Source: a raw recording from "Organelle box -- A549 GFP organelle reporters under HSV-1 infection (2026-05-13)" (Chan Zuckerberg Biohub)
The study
Live A549 human lung adenocarcinoma cells, each well carrying one GFP-tagged organelle marker, were left uninfected or infected with mCherry-tagged herpes simplex virus 1 (HSV-1) at MOI 3 and imaged by spinning-disk confocal.

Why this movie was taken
It is one of 16 infected fields (well B2) with the GOLGA2 marker; 9 uninfected fields (well A2) are the control. The collection records organelles alongside infection; this field was not chosen for what it shows. Top left: GFP-GOLGA2 (Golgi apparatus), a maximum projection that may not span the full cell depth. Top right: label-free phase, one plane, reconstructed from brightfield. Bottom left: the virus's mCherry, which fills infected cells, one plane. Bottom right: Hoechst (DNA), one plane. Eight frames, every 3 h from 0 to 21 h after virus was added; 0.352 µm per pixel. Cells can move, divide or detach unseen between frames. Fluorescence has gamma 0.7 and fixed contrast; the brightest parts can saturate. Bleaching, drift and focus are uncorrected. Fields of one well may overlap and are not independent replicates.

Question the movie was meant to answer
Do Golgi marker distribution, cell shape, nuclear DNA staining and viral mCherry signal change over 21 h after virus addition, and if so when and in which cells?

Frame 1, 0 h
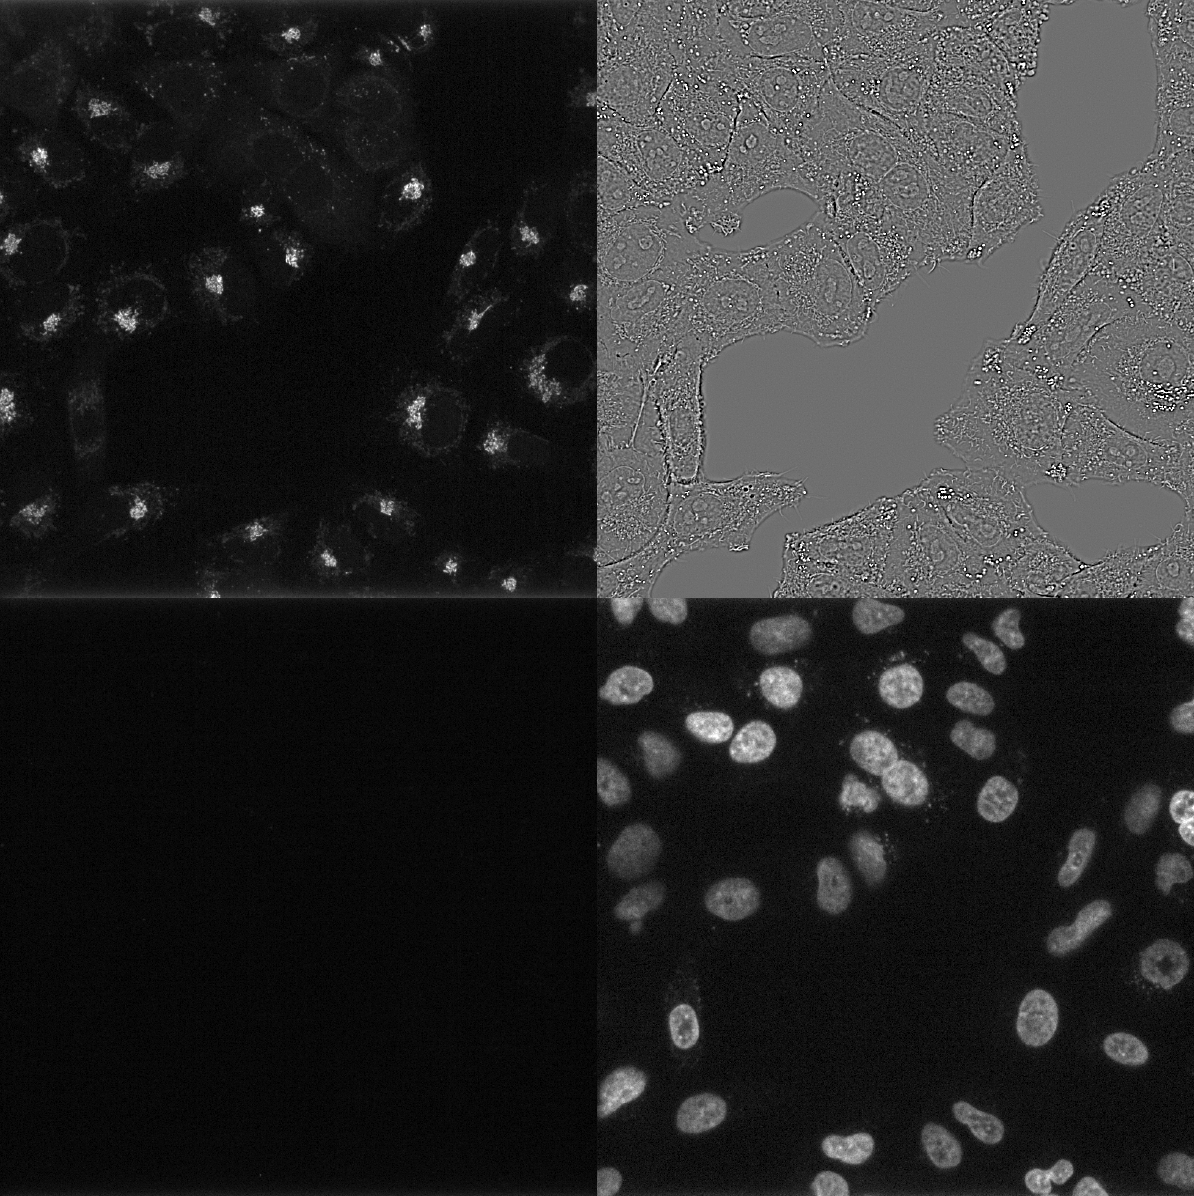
These A549 lung epithelial cells still organise their secretory pathway as uninfected cells normally do. GOLGA2 (GM130), a matrix protein of the cis-Golgi, helps tether incoming vesicles and link stacks, while microtubules and dynein hold the ribbon near the centrosome. Most cells accordingly show one compact, granular GOLGA2 cluster against one side of the nucleus. A few, including a group in the upper middle of the field, have only faint, scattered or diffuse marker; with no viral signal yet, this more likely reflects uneven tag expression or pre-existing cell state than infection.

HSV-1 tests this arrangement. From other work, its capsids travel along microtubules to the nucleus, where viral DNA is transcribed and replicated in compartments that push host chromatin aside. Viral glycoproteins then pass through the Golgi, capsids gain their final envelope from trans-Golgi or endosomal membranes, and the Golgi often fragments.

At 0 h no cell has detectable mCherry, as expected before viral genes are expressed; it cannot show which cells have taken up virus. The cells are spread in flat, adherent islands with open gaps, and most nuclei are oval or lobed with textured Hoechst staining. One narrow, sharp-edged cell beside the gap has a small nucleus and diffuse GOLGA2, so not every abnormality seen later need be viral.

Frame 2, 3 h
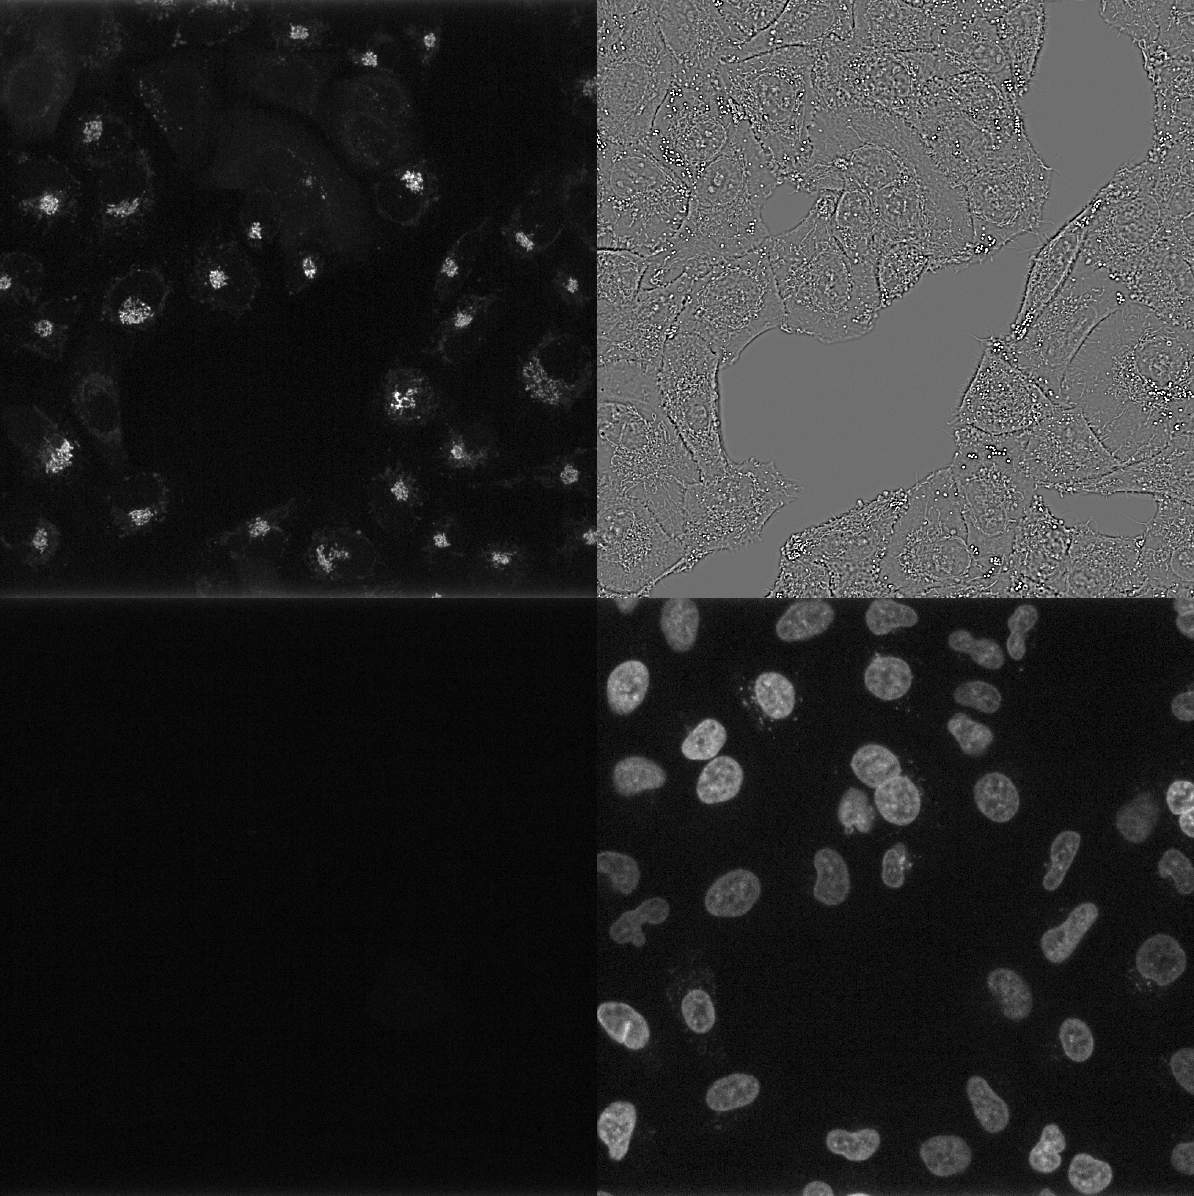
The cells still behave mainly as a motile epithelial layer, with no clear sign of productive infection. mCherry stays at background in nearly every cell; the one possible exception is a barely perceptible haze over a cell at the right edge of the large gap. That cell has drawn in its margin, its nucleus looks smaller, and its GOLGA2 is gathered into coarser, brighter clumps. Early viral expression could explain this, but so could ordinary retraction, so later frames must decide. From other work, HSV-1 immediate-early genes can already be active by 3 h, before enough mCherry has accumulated and matured to be seen.

Elsewhere most Golgi remain compact and juxtanuclear, moving with their cells, and the faint-GOLGA2 group stays faint. Neighbours have narrowed the small hole in the left island, and the formerly narrow cell has spread, so it was not dying. Hoechst dims broadly but nuclei keep their chromatin texture, which suggests dye loss, bleaching or focus rather than viral chromatin displacement.

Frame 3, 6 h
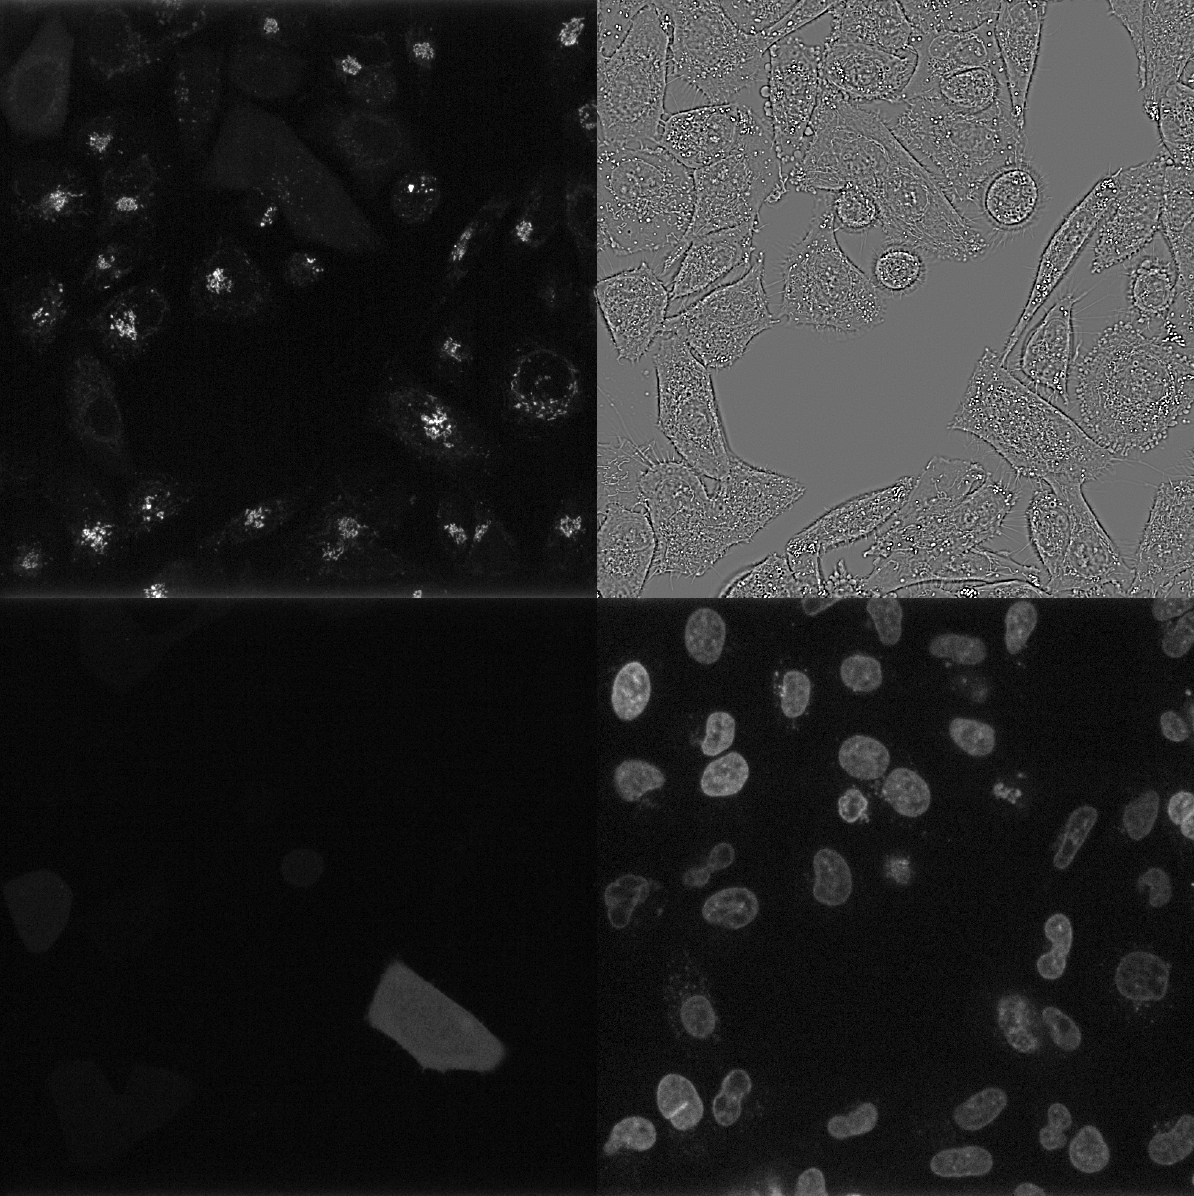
Viral gene expression is now visible, out of step between cells, and infected cells appear to be fusing. The cell suspected at 3 h beside the large gap is filled with mCherry, confirming that the earlier haze was early expression. One unbroken mCherry outline now encloses both its nucleus and that of a neighbour that was separate and dark at 3 h, and their two GOLGA2 clusters have become one coarse cluster. At lower left, two formerly separate cells likewise share one dim, even mCherry outline. HSV-1 fusion proteins on the cell surface could join such cells; overlap cannot be wholly excluded. Strong expression does not yet require Golgi dispersal, although the brightest cell's first nucleus is mottled, probably where viral replication compartments displace chromatin.

Dimmer mCherry also marks a left-edge cell, a rounded cell at the gap and an upper-left cell. In the left-edge cell, GOLGA2 has loosened into clumps and DNA outlines a dim nuclear interior, consistent with viral chromatin margination.

Several cells retract and the islands lose cohesion, while uninfected fields go on spreading. Of two other rounded cells, the smaller has a trace of mCherry and ring-like DNA; the larger has none, with irregular DNA clumps and condensed GOLGA2 spots, which mitosis or apoptosis could explain. A large right-hand cell without clear mCherry now has GOLGA2 around its whole nucleus, so redistribution alone does not identify infection.

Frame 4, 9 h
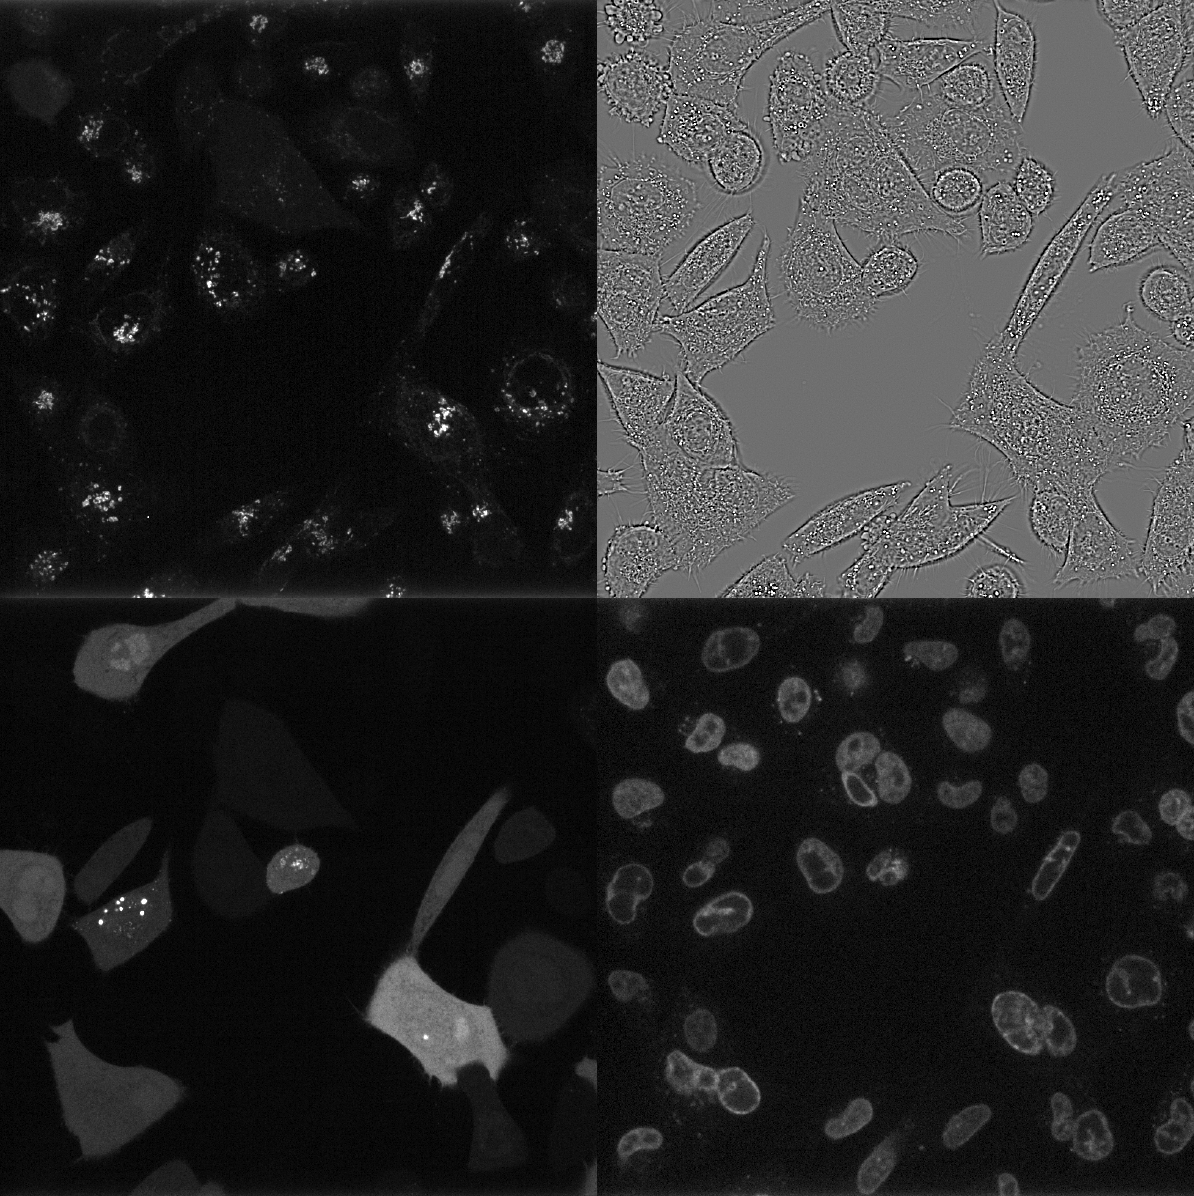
More infected cells are now expressing viral genes, still asynchronously: at least a dozen contain mCherry, and those positive at 6 h are brighter. This fits different start times from the original inoculum; new spread cannot be separated. Several nuclei have chromatin rims around dim interiors, and in the upper-left infected cell mCherry concentrates in Hoechst-poor patches, probably viral replication compartments. Bright mCherry spots over the nucleus of a left-island cell could be viral assemblies or aggregated reporter.

Cell fusion probably continues. The large upper-middle cell, with two nuclei since 0 h, has gained a third, small and already rimmed, where the faintly positive rounded cell with ring-like DNA lay at 6 h. That cell is no longer seen separately, and weak mCherry now fills the whole large cell evenly. Its two original nuclei remain textured, so the infection may have entered with its neighbour. In the joined lower-left cell, two GOLGA2 clusters have become one.

The Golgi does not follow mCherry level: a central cell with only faint mCherry has scattered its GOLGA2 into puncta, whereas the brightest cell keeps a clumped one. The large right-hand cell with perinuclear GOLGA2 is now mCherry-positive, so its earlier redistribution may have been early infection.

The larger rounded cell of 6 h was probably mitotic: two small adjacent cells with nuclei and GOLGA2 clusters now lie there. A third round cell beside them is of uncertain origin.

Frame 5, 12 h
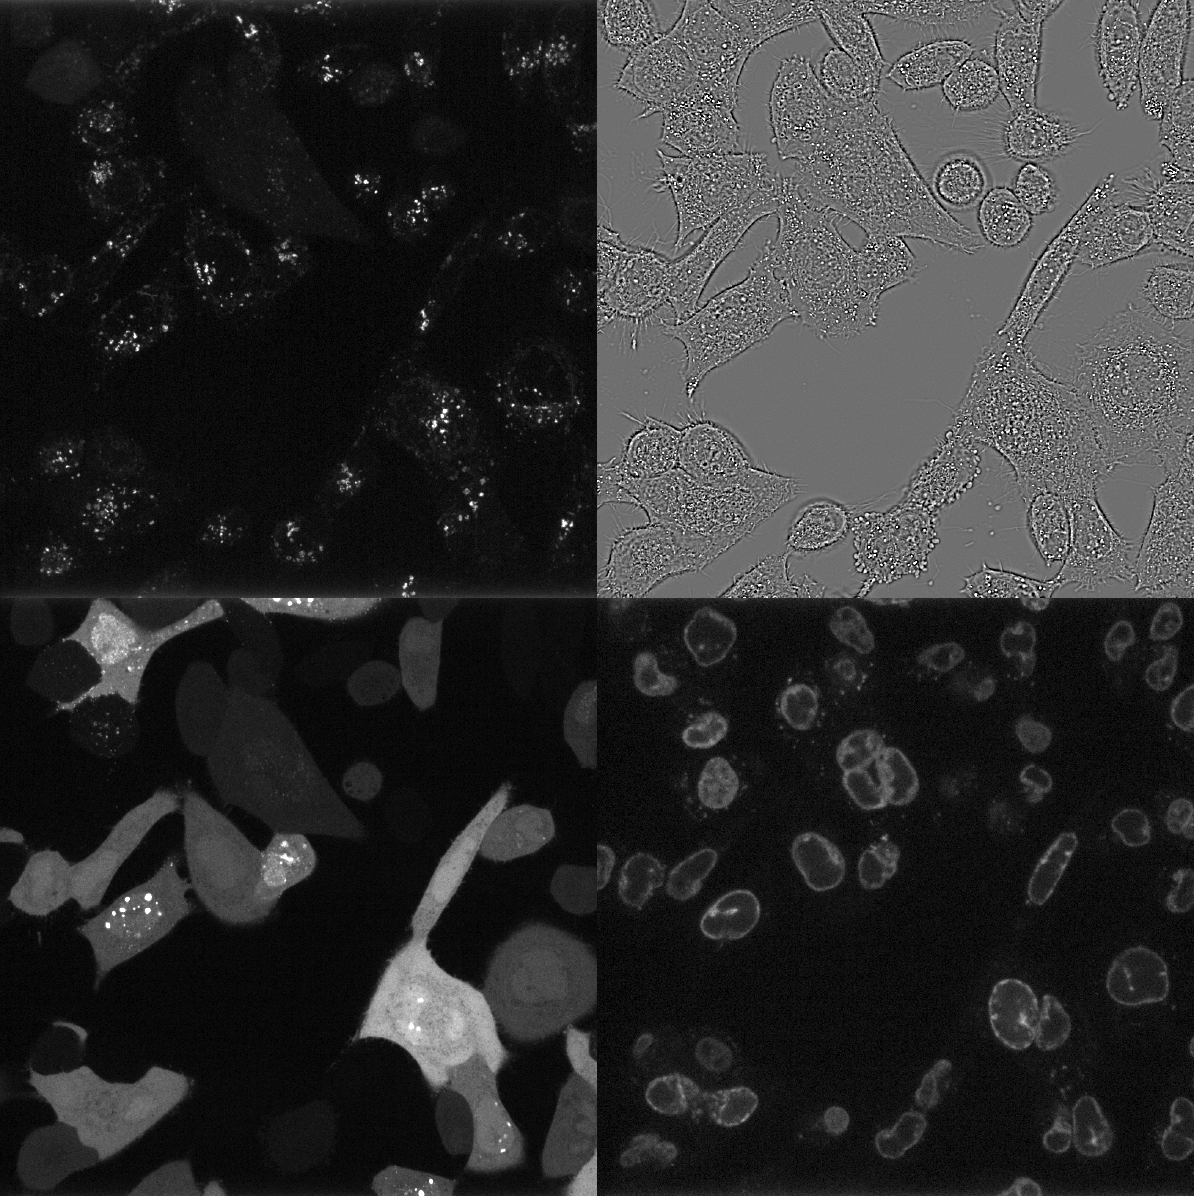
Infection has moved toward its late phase in many cells: mCherry brightens in nearly all cells already positive, and additional dim positives appear. The central cell that scattered its GOLGA2 while mCherry was faint is now much brighter, with DNA reduced to a rim, so Golgi loosening there preceded strong reporter accumulation. In the large upper-middle cell the two original nuclei, still textured at 9 h, now show dim interiors and rims beside the small incoming nucleus, as expected if viral proteins and genomes spread through a shared cytoplasm.

Golgi dispersal now reaches strong expressers too. The left-island cell with bright nuclear spots has turned its compact GOLGA2 cluster into puncta, and the brightest cell's clump has loosened, though a central part remains. Uninfected cells keep compact ribbons at this time, so infection is the likely cause; viral ICP0 can dismantle microtubules that hold the ribbon together (PMC2882321), and heavy glycoprotein traffic may add to it. Several mCherry-negative or very dim cells at the bottom keep tighter clusters, although some have rounded or become lobed, so shape still misleads.

In the upper-left cell, granular mCherry fills the nuclear region and new puncta appear in the cytoplasm and along its edge. If the tag marks a virion protein, this could be assembly and export. A neighbour below has puncta but little diffuse mCherry: possibly particles received from it, or early expression.

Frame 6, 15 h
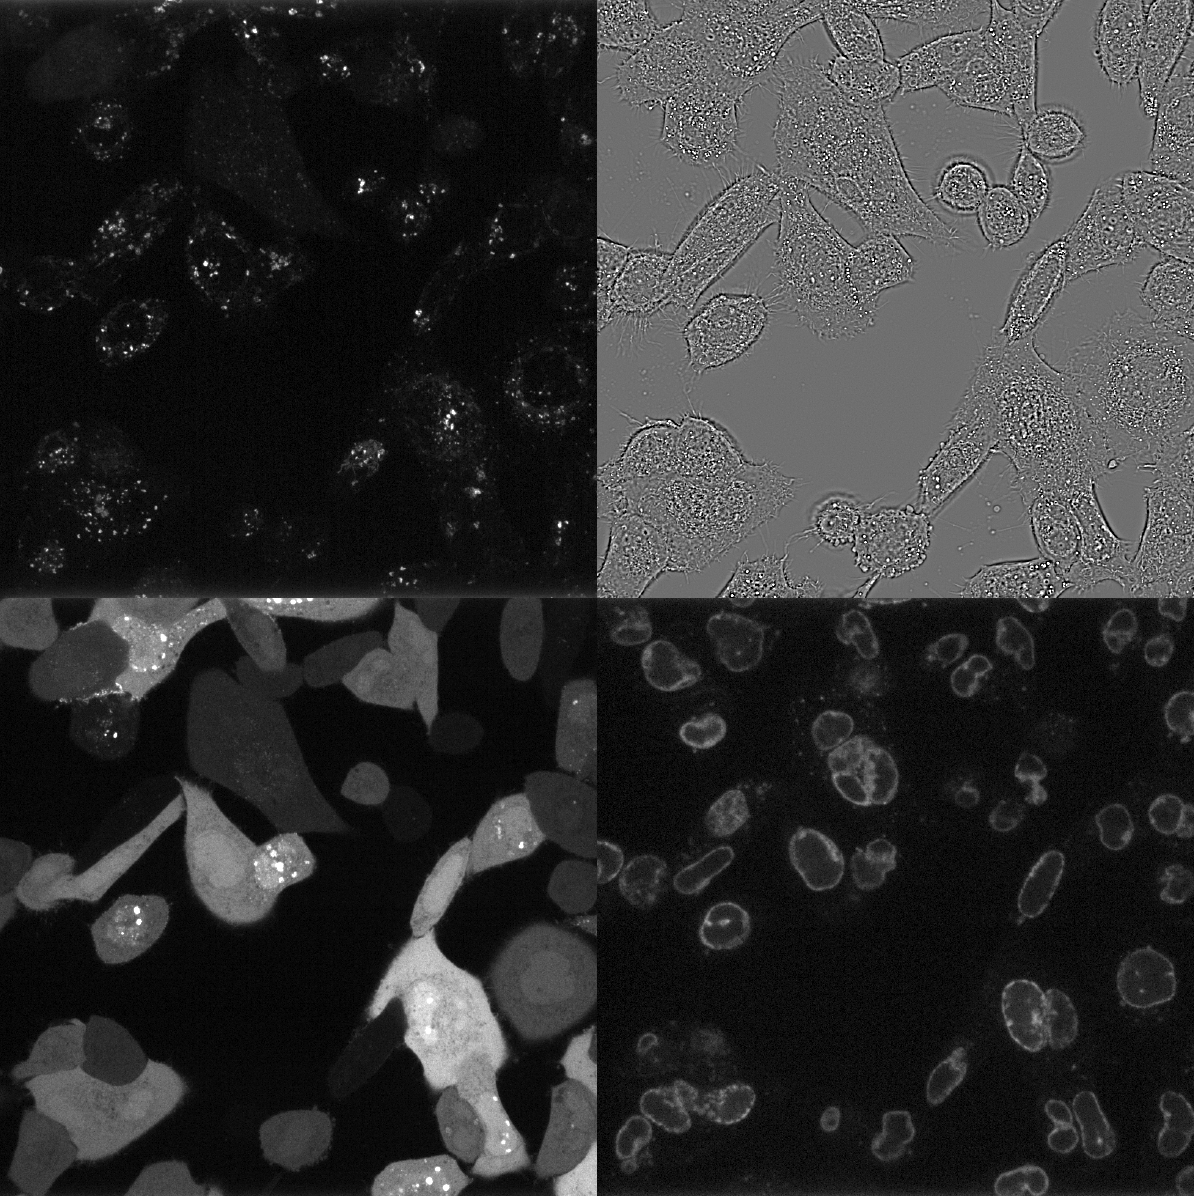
Viral expression has now reached nearly every cell, and late starters account for much of this interval's change. Bottom and lower-left cells that were dark or very dim at 12 h now have clear diffuse mCherry. Delayed expression from the inoculum or secondary infection could explain them.

Fusion appears to have added another cell to the large upper-middle one. The oval neighbour, dimmer and separated by a visible boundary at 12 h, now has the same mCherry level with no boundary, and its nucleus has moved beside the other three. Sharing reporter among four nuclei would complicate brightness as a measure of infection.

In the upper-left cell, fine nuclear granules have given way to fewer, larger spots, while mCherry puncta line its border with two neighbours. If they contain virions, this suggests export to cell contacts, but aggregates remain possible. The left-island cell with nuclear spots has withdrawn its processes and rounded, leaving thin retraction fibres, probably as adhesion and cytoskeleton fail.

GOLGA2 spreads further into puncta in the lower-left expressers. A weakly positive spindle cell beside the brightest one keeps a tight cluster, yet its DNA already forms a rim around a dim interior. Conversely, an elongated left-island cell with barely detectable mCherry and textured chromatin now has scattered GOLGA2. Nuclear and Golgi remodelling can therefore start in either order, although shape change may contribute to the latter.

